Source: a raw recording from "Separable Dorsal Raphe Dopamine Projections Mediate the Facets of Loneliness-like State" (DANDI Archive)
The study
The authors ask how dorsal raphe dopamine input and 24 h of social isolation affect the way central amygdala neurons represent social and non-social stimuli. Freely moving DAT-Cre mice explore a three-chamber arena for 5 min, then for 10 min with an unfamiliar juvenile mouse under one cup and a new object under another. Sessions were run group-housed, with or without red light on dopamine axons, and after isolation.

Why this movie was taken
It is one of many sessions in that comparison. Male C443 (intermediate rank) is a no-opsin control (tdTomato only in dopamine neurons), isolated for 24 h, with no red light. Central amygdala neurons express GCaMP7f (brighter when active), filmed by one-photon miniature microscope through a GRIN lens. Left: spatially band-pass filtered, motion-corrected fluorescence; dark halos round active cells come from the filter, and an outer ring is the lens rim. Right: change from each pixel's 25th percentile in this clip, lightly smoothed. The clip starts 7.2 min into a 16 min recording, by protocol with juvenile and object present; approach times are not given. It runs 0 to 59.7 s, 200 frames about 0.3 s apart, each averaging six raw frames, so faster changes are blurred. Scale not recorded.

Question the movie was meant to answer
Which central amygdala neurons change their calcium signal during this session, when, and by how much?

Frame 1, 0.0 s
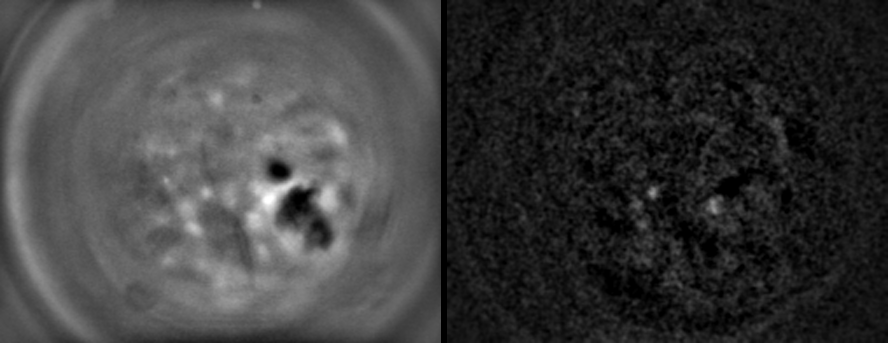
The central amygdala is a mostly GABAergic nucleus whose neurons inhibit one another and send inhibitory output to brainstem, hypothalamic and other targets that shape defensive, appetitive and arousal responses. When a neuron fires, calcium enters through voltage-gated channels, binds GCaMP7f and raises its fluorescence; the signal decays over a fraction of a second to seconds as calcium is cleared, so it follows bursts of spiking better than single spikes. Dorsal raphe dopamine neurons, which in other work respond to isolation and promote social seeking, project here and can tune these cells through dopamine receptors and co-released transmitter. This male has no opsin and receives no light, so the session samples the network after 24 h alone, with a juvenile and an object available, without imposed dopamine release.

At this moment the population is mostly near its own low baseline. Only a few cell-sized spots exceed it modestly: one beside the dark patches, another some distance away with a fainter neighbour or two, suggesting sparse, weak activity or the tail of earlier transients. The steady bright spots in the filtered image need not be firing; they may reflect resting calcium or strong expression. The sharply dark patches are probably vessels or other absorbing tissue, deepened by the filter.

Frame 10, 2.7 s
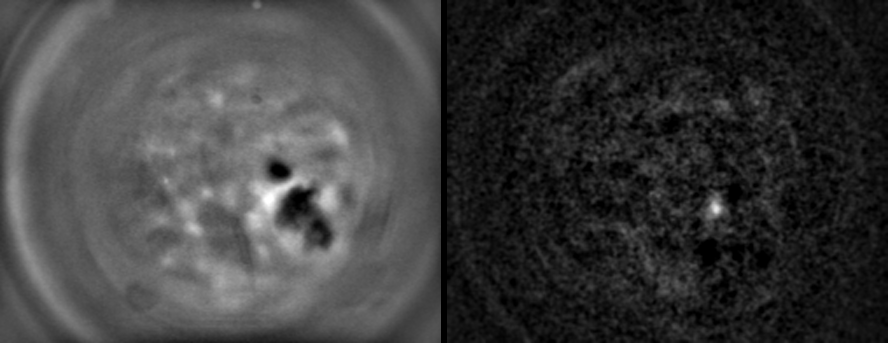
One neuron beside the dark patches is probably starting a burst of spikes, loading calcium faster than it can pump it out. Its GCaMP7f signal stays modest and diffuse through 1.8 s, strengthens by 2.4 s, then sharpens into a compact bright spot at 2.7 s, so most of the rise falls within the last second. The distant cell that was also above baseline fades over the same interval, consistent with clearance after an earlier, weaker transient. Because its neighbours do not rise with it, this looks like a drive to one cell rather than a nucleus-wide arousal signal; which input excited it, or released it from local inhibition, cannot be told here.

The scattered brightening at 0.9 s was probably brain movement, not synchronous firing, since the lens rim changed too. Residual movement could still add to this cell's signal, as it borders high-contrast tissue.

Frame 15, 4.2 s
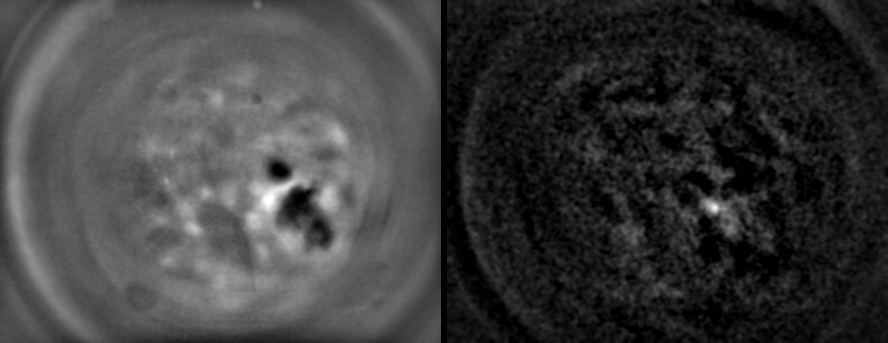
The neuron beside the dark patches stays active instead of falling back to rest. Its GCaMP7f signal holds near the 2.7 s level through 4.2 s, with no clear further climb and no steady decay. A single brief burst would probably have begun to fade over 1.5 s, so the cell is probably still spiking, with calcium entry roughly matching extrusion and buffering. Slow clearance after a strong burst could also contribute. The spot persists while the flanking patterns change, which strengthens the case for a real calcium rise over movement alone.

No other neuron clearly joins it. The faint extensions on one side at 3.0 s and on the other at 4.2 s are too inconsistent to be a recruited neighbour or spreading dendritic calcium. By 4.2 s the lens rim and tissue edges shift too, so the patchy dips around the cell are more likely residual movement than inhibition of its neighbours. Whether the juvenile, the object or self-paced movement sustains this firing is unknown.

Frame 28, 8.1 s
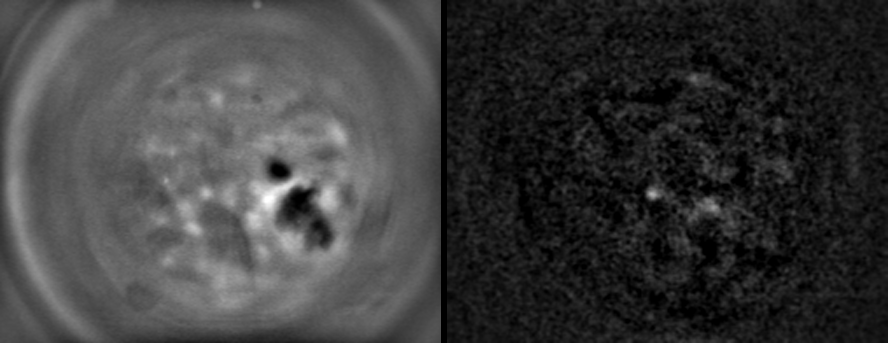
The distant neuron that was clearing calcium when the clip began now starts a burst of its own, while the first cell, beside the dark patches, dims. The distant cell's GCaMP7f signal has returned to a low level by 4.8 s, appears at 5.4 s, is strong by 6.0 s, holds through 6.9 s and is weakening by 8.1 s. This fast rise and slow fall fits a short spike train followed by calcium clearance, perhaps with some continued firing. The spot is compact, sits exactly where this cell glowed at 0.0 s, matches a cell-sized spot in the filtered image and lies away from the high-contrast edges, so movement explains it poorly.

The first neuron dims and blurs by 6.0 s, recovers slightly around 6.9 s, then drops again, probably as its firing becomes weaker or intermittent. Mutual inhibition could produce such a handover, but the first cell was fading before the second appeared and both then stay elevated together. Separate or differently timed inputs are equally plausible. The faint patch between the dark areas, gone by 8.1 s, is probably residual movement.

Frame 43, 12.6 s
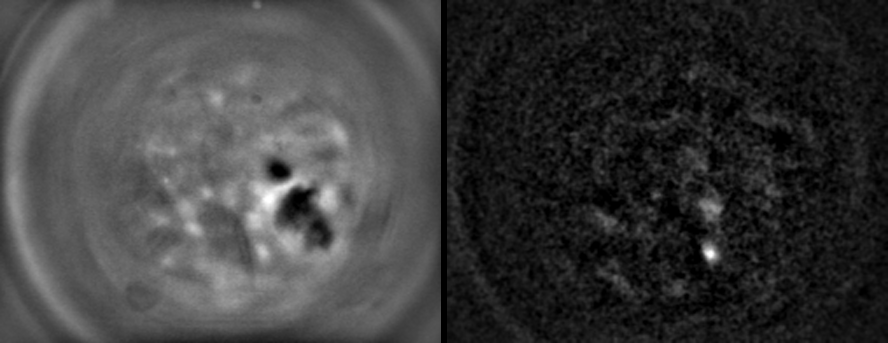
A third neuron now fires the strongest burst so far. It lies near the first cell, on the same side of the dark patches. Its GCaMP7f signal is at or below baseline through 11.1 s, strong by 12.0 s and brighter still at 12.6 s, so calcium entry still outpaces clearance up to that point. Its rise, about 14 units of filtered fluorescence, compares with about 9 for the second neuron's burst. The matching cell-sized spot in the filtered image also brightens without obvious displacement, which favours real activity over movement.

The second neuron fades from 8.1 s and is nearly at rest by 11.1 s, a decay over seconds that fits calcium clearance with perhaps a few late spikes. The first neuron fluctuates instead of fading steadily and is clear again at 9.6 and 12.0 s, suggesting repeated or sustained firing. Its overlap with the third cell argues against strict mutual silencing, though weaker inhibition remains possible.

The faint, elongated patches farther from the dark tissue, present from about 10.2 s, could be out-of-focus activity or residual movement.

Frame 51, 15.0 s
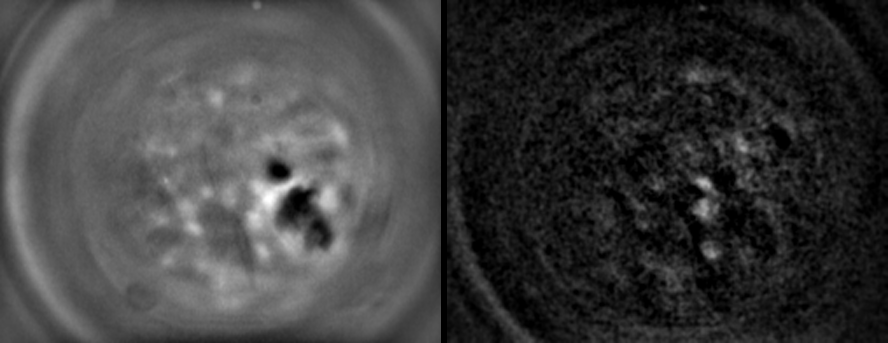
A fourth neuron joins in as the third stops its burst and starts to clear calcium. The new spot lies between the first cell and the small round dark patch. Its GCaMP7f signal is at rest at 14.4 s, faint at 14.7 s and clear at 15.0 s. The lens rim and dark edges change at the same moments, but the tissue itself shifts too little to make a compact spot this bright, so the start of a spike train is the likelier cause.

The third neuron's signal is highest around 12.6 s, drops by 13.5 s and keeps sinking, yet it still holds about two thirds of its peak height at 15.0 s. A rise within about 1.5 s followed by a fall over many seconds fits a spike train whose calcium is removed slowly by pumps and exchangers, probably with some late spikes. Fast GCaMP7f responses can fall by half in about 0.3 s in fly visual neurons [PMC10060165], so the indicator alone probably does not set this pace.

The first neuron stays elevated and declines only gently while its neighbours rise and fall, so one cell has little visible effect on the other. The weak patches farther away, beyond the round dark patch, are diffuse and could be out-of-focus activity or movement.

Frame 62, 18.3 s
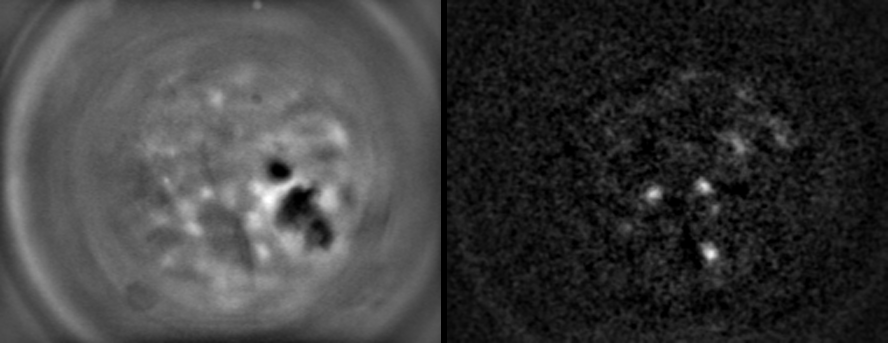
Several central amygdala neurons now fire in overlapping bursts, staggered rather than synchronous. Along the row of three spots beside the dark tissue, the third neuron, farthest from the small round dark patch, dims until 16.5 s, then reloads with calcium within about a second, peaking near 17.4 s and staying bright at 18.3 s. It had not emptied after its burst near 12 s, so the new calcium adds to a remainder. The cell at the other end, next to the round patch, is the one that began at 14.7 s: it reaches its full height by about 16.5 s and stays there, consistent with continued firing. The distant neuron that burst near 6 s is faint at 17.7 s and clear at 18.3 s, so its next burst has just begun.

The blurred middle spot is the first neuron, active since early in the clip and now fading as its calcium is cleared. A source near the far tissue edge has a small transient, quick to rise at 16.5 s and already declining by 18.3 s. The broader glow beyond the round patch swelled over several seconds and persists when the lens rim steadies, which makes out-of-focus neurons or neuropil plausible. Shared input with different delays, or independent inputs, could explain the staggering.

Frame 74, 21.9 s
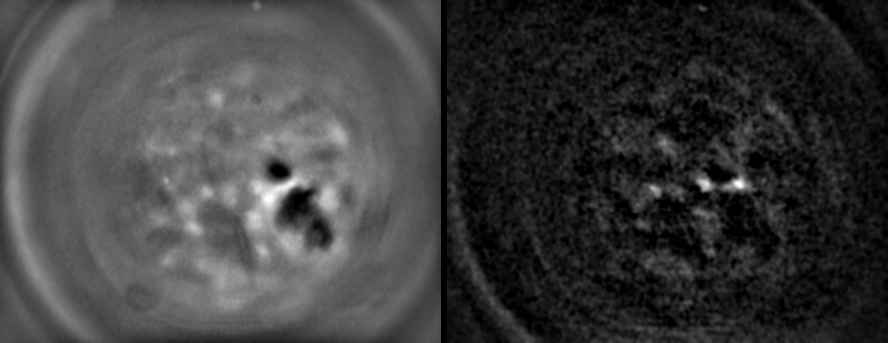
A new source between the dark patches switches on as the earlier bursts wind down. Its GCaMP7f signal is absent at 20.4 s, clear at 20.7 s and near its peak by 21.3 s, then begins to fall, the fast rise and slower decay of a calcium transient. The lens rim is quiet at this onset and shifts only around 21.6 to 21.9 s, so movement explains the rise poorly, though it probably adds the dark dips and patches seen then. The source is a short streak that follows the edges of the dark tissue, so it may be a partly hidden neuron or a process; a change in vessel calibre remains possible. A weak spot farther from the dark tissue brightens at the same moment, perhaps a dim neuron.

The other bursts end at different rates, so these neurons are not being switched off together. In the cell farthest from the round patch, the signal falls from about 17.4 s and is roughly halved by 21.3 s. The distant neuron holds its signal until about 20 s, then dims gradually. Both declines fit spiking that slows or stops while pumps and exchangers clear calcium. The cell beside the round patch stays bright, probably because it is still firing.

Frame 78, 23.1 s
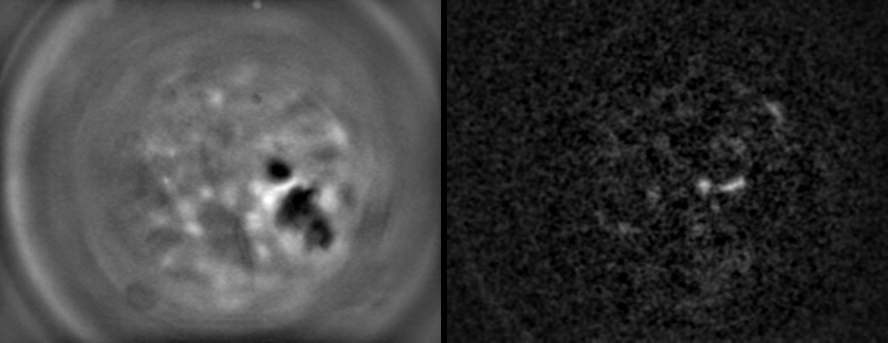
Two sources now dominate the field, the neuron beside the round dark patch and the streak between the dark patches. The neuron's GCaMP7f signal dims slightly from 21.9 s but remains compact and bright at 23.1 s, so it is probably still spiking often enough to offset much of its calcium clearance. The two neurons that burst earlier keep emptying without a fresh burst: the distant one retains nearly half of its rise, and the one at the far end of the row about a third, so both still carry calcium although they look faint.

The streak stays sharp as the lens rim settles and the broad patches vanish. It has fallen smoothly to about two thirds of its peak, which fits calcium clearance in an active cell or process partly hidden by the dark tissue. Its edge-hugging shape still allows a change in vessel calibre. A weaker spot beyond the dark tissue appears around 22.5 s but becomes elongated by 23.1 s, so it is not yet a convincing neuron.

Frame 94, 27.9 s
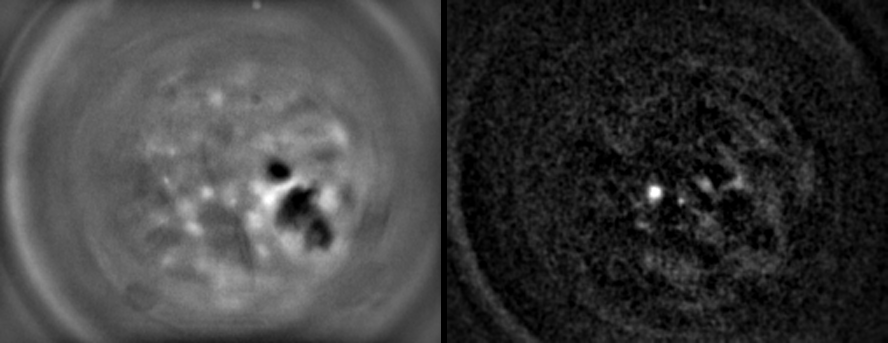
The distant neuron, the one that burst near 6 s and again near 18 s, fires its strongest burst so far. It lies well away from the row. Its GCaMP7f signal is near rest at 25.5 s, clear at 26.4 s and intense by 27.0 s, when the lens rim is steady, so movement cannot explain it. The rise is about 14 units of filtered fluorescence, against 9 to 11 in its two earlier bursts. It stays bright at 27.9 s, so spiking probably continues or calcium has barely begun to clear. The gaps between its bursts, about 12 and 8 s, suit recurring input better than a regular intrinsic rhythm, though three bursts cannot settle this.

The cell beside the round patch has dimmed by about a third from its plateau but is still elevated, so it neither starts nor stops with the bursting neuron. The streak between the dark patches fades slowly in a mostly steady image, which favours real calcium clearance in a process or a partly hidden cell. A tiny spot between the distant cell and the row brightens from about 26.7 s and outlasts the nearest rim shift, so a weakly active cell or process is plausible. The row-end neuron is quiet.

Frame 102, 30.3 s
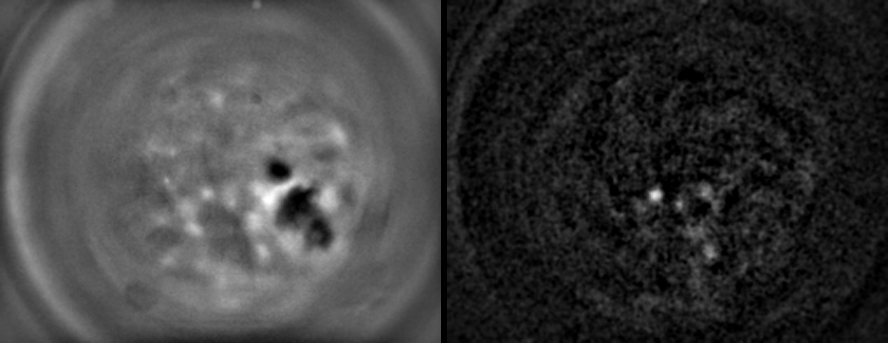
The distant neuron passes its peak and slowly clears calcium, while the neuron at the far end of the row starts a new burst. The distant cell's GCaMP7f signal weakens in small steps from 27.9 s but is still a clear, compact spot at 30.3 s, with more than half of its rise remaining three seconds after it became intense. Its two earlier bursts also faded over several seconds, so this tail need not mean unusual firing; slow clearance, with perhaps a few late spikes, would do.

The row-end neuron had been quiet since about 25 s. Its signal rises at 30.0 s and is clear at 30.3 s, in the spot where it burst near 12 and 17 s, so this is probably the start of its third burst. It begins while its distant neighbour is declining.

The tiny spot between the distant cell and the row persists at 28.8 and 30.0 s while the lens rim is fairly steady, so a weakly active cell or process is plausible. The sudden patchwork at 29.4 s comes with a strong rim shift and largely vanishes by 30.0 s, marking brain movement, not population firing. The cell beside the round patch is only faintly elevated at 30.3 s.

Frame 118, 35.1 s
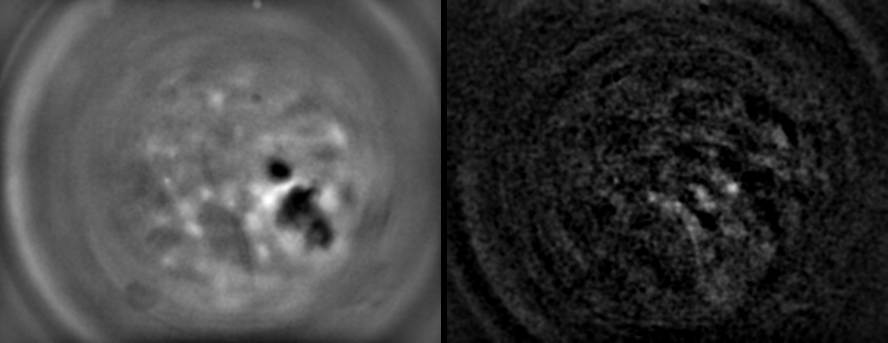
The active neurons fall back toward rest, leaving little clear activity by 34.2 s. The distant neuron steps down from 30.3 s to a faint remnant at 34.2 s, about seven seconds after its burst became intense. That tail follows much the same course as its earlier ones, so clearance with a tapering of spikes is enough to explain it.

The neuron at the far end of the row completes a short third burst: it peaks at about 30.6 s, weakens by 31.8 s and has lost about half of its rise by 33.6 s. It was active while the distant cell was declining, so the two probably receive at least partly separate drive. The tiny spot between them also persists faintly to 34.2 s, supporting a weak real source.

The source between the dark patches brightens again from 34.8 to 35.1 s, where it brightened near 21 s. The lens rim shifts at the same time: a thin curved line traces a tissue boundary and dark dips flank the dark patches, so movement contributes to the wider pattern. The spot itself gains more than that small displacement should produce, so renewed activity there is plausible, but it must persist once the image steadies.

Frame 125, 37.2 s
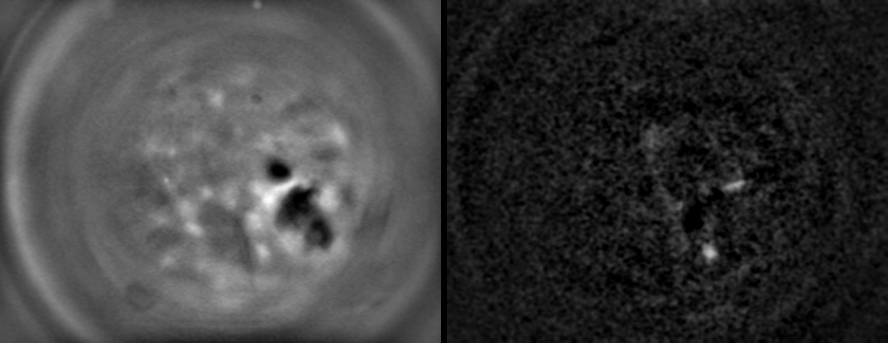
As the tissue settles, one neuron begins a new burst of spikes, probably the cell at the far end of the row, farthest from the round dark patch. Its GCaMP7f signal is not distinguishable at 36.6 s, is faint at 36.9 s and is compact and bright at 37.2 s. The lens rim is then steady and the spot matches a cell-sized spot in the filtered image, so calcium entry explains it better than movement. If this is the same neuron, it is its fourth burst, again after an irregular gap, as recurring input would produce.

The curved boundary line and patchwork vanish as the rim settles, confirming brain movement. The spot between the dark patches peaks during that movement, then persists as a weaker, narrow streak, so a partly hidden active process and local tissue displacement both remain possible. A compact dip nearer the round patch could be a neighbour firing less, but it follows the movement beside high-contrast tissue, so inhibition is not established.

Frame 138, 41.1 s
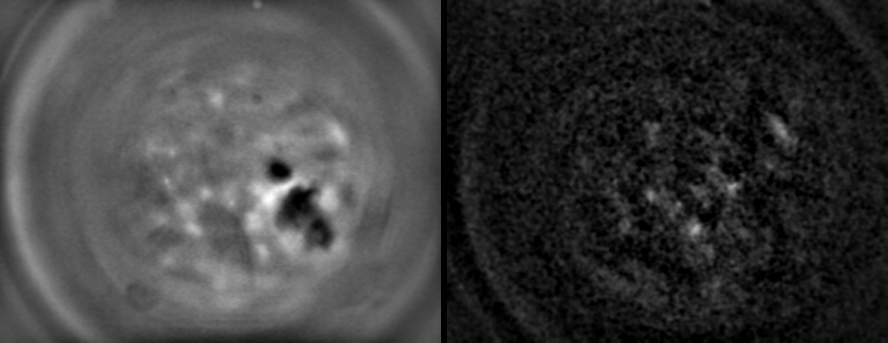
The neuron at the far end of the row finishes a short burst and clears its calcium. Its GCaMP7f signal is strongest near 37.5 to 37.8 s, weakens from 38.4 s, is faint by 40.5 s and is hard to distinguish at 41.1 s, when most of the rise has gone. This three-second decline resembles the one after its third burst, so similar spike trains and the same clearance would explain both.

The streak between the dark patches does not follow that cell: it persists at nearly constant strength through the steady images from 37.2 to 39.9 s while the neuron fades. A separate, partly hidden active source is plausible, though a lasting vessel change could look the same. The deep dip by the row fills in as the image settles, so movement may have caused part of it.

At 40.8 to 41.1 s two sources begin to rise within a frame or two of each other, the distant neuron, now starting its fourth burst, and an elongated patch near the far tissue edge, where a small transient occurred near 17 s. The lens rim shifts at the same moment and other scattered spots appear, so movement adds to the picture. The two rises coincide with known source positions, which makes nearly simultaneous firing plausible; persistence would confirm it.

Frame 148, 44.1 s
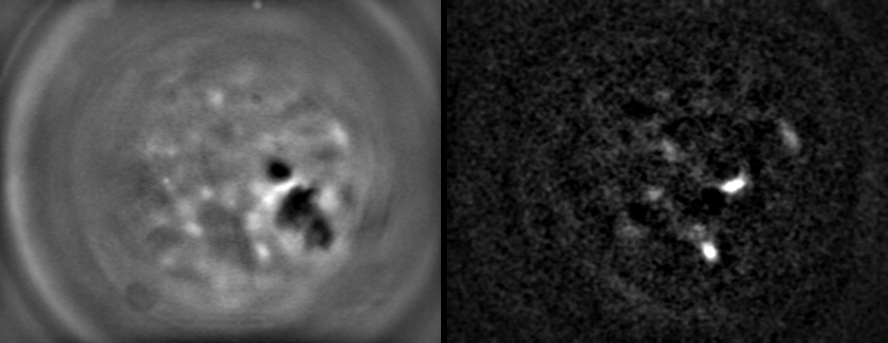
The neuron at the far end of the row fires its fifth burst, and a source between the dark patches follows within about a second. The neuron's GCaMP7f signal is near rest at 42.6 s, bright by 43.2 s and still intense at 44.1 s; the rise, about 16 units of filtered fluorescence, is larger than in any of its earlier bursts. The neighbouring source is faint at 43.2 s, then rises steeply through 44.1 s while the lens rim is nearly steady, strengthening the case for a partly hidden active cell or process. The adjacent dip could be deepened by the filter. Shared input could explain the close timing, but the two were active separately before, which argues against tight coupling.

The distant neuron has fired its fourth burst: it peaks near 42.0 s, rises by about 12 units and is fading by 44.1 s. The elongated patch near the far edge peaks at about the same time and outlasts the rim shifts, dimming slowly, so real activity there is likely. The two start together about two seconds before the row-end cell, which hints at clustered input. A dim neuron farther from the dark tissue also brightens from 43.2 s. The patchwork at 42.6 s was movement.

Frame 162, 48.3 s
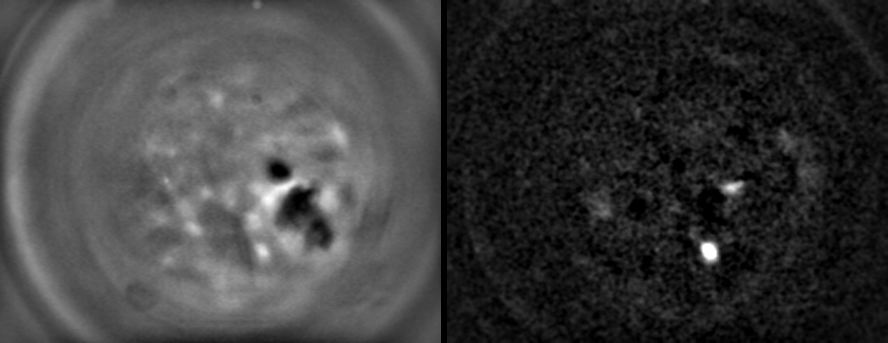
The neuron at the far end of the row fires again before it has cleared the calcium from its previous burst. Its GCaMP7f signal dims from 44.1 s to a low around 46.5 s, climbs again by 46.8 s and is intense at 47.7 and 48.3 s, well above its height at 44.1 s. The rise itself, about 16 units of filtered fluorescence, is the same as in the burst before, so the greater height comes mainly from new calcium added to the remainder and need not mean a stronger spike train. The spot stays compact and in place, so movement explains the rise poorly.

The source between the dark patches stays bright while this neuron climbs and weakens only at about 48.3 s, so it neither rises nor falls with each burst. The dip beside it does not scale with its brightness, being deep at 48.3 s as the streak fades, which weakens simple tissue displacement as the sole cause.

The distant neuron and the far-edge patch both fall close to baseline. A diffuse glow on the opposite side of the field, from 46.8 s, could be out-of-focus activity or movement.

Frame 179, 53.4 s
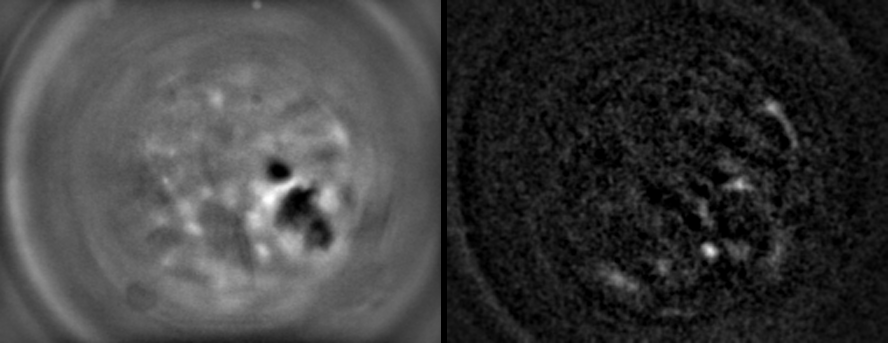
The neuron at the far end of the row now winds down from its tallest calcium peak so far and clears it slowly. Its GCaMP7f signal is highest near 47.7 s, has fallen by about a third by 51.0 s and by about half at 53.4 s. The spot looks evenly bright through 49.2 s only because the change image is at its ceiling; the filtered image shows a continuous decline. Half-clearance in about five to six seconds is only a little slower than after its earlier bursts, so a few late spikes or a larger calcium load would account for it.

The source between the dark patches is still bright at 49.2 s and then declines alongside this neuron. Its neighbouring dip also becomes shallower by 50.1 s, which keeps local displacement or a vessel change possible. A small spot at 51.0 to 51.6 s lies where the first neuron was active early on and could be weak firing there, but a shifting dip borders it.

At 53.4 s, the curved boundary line and scattered patches come with a slight lens-rim shift, so brain movement fits better than recruitment. The diffuse glow on the opposite side of the field has gone.

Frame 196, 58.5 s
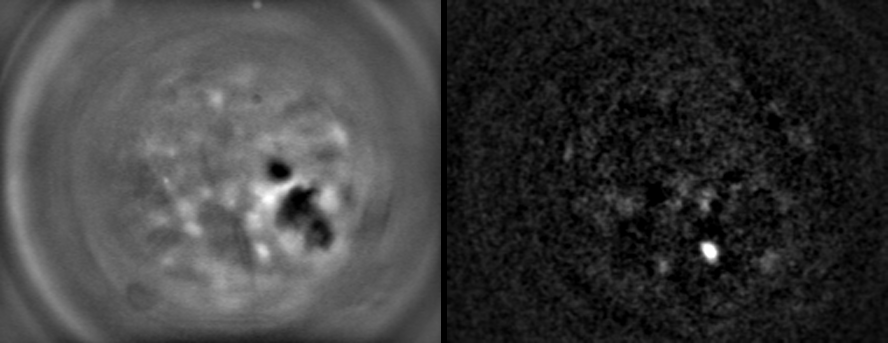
The neuron at the far end of the row fires again before clearing its last calcium load, its seventh burst. Its GCaMP7f signal sinks to less than half of the previous peak by 54.3 s, climbs to an intense, compact spot by 55.2 s and peaks at about 56.1 s. The rise, about 19 units of filtered fluorescence, is its largest. The spot then looks steady through 58.5 s, but the change image is at its ceiling; the filtered image shows that about a quarter of the peak has already gone. The cell has therefore reduced or stopped its spiking and is clearing calcium, not holding a plateau. The spot persists as the other patterns change, so movement cannot explain it. The darkening around it probably comes from the filter, not from inhibited neighbours.

A middle spot in the row brightens at 54.3 s and another near the round patch by 55.2 s. Both break into a faint curved pattern and fade, so weak firing and tissue displacement remain possible. The source between the dark patches continues its slow decline. A small spot away from the row, already slightly raised before 54 s, brightens to a peak near 57.3 s and then falls, probably a weakly active neuron. No population-wide recruitment accompanies the burst.

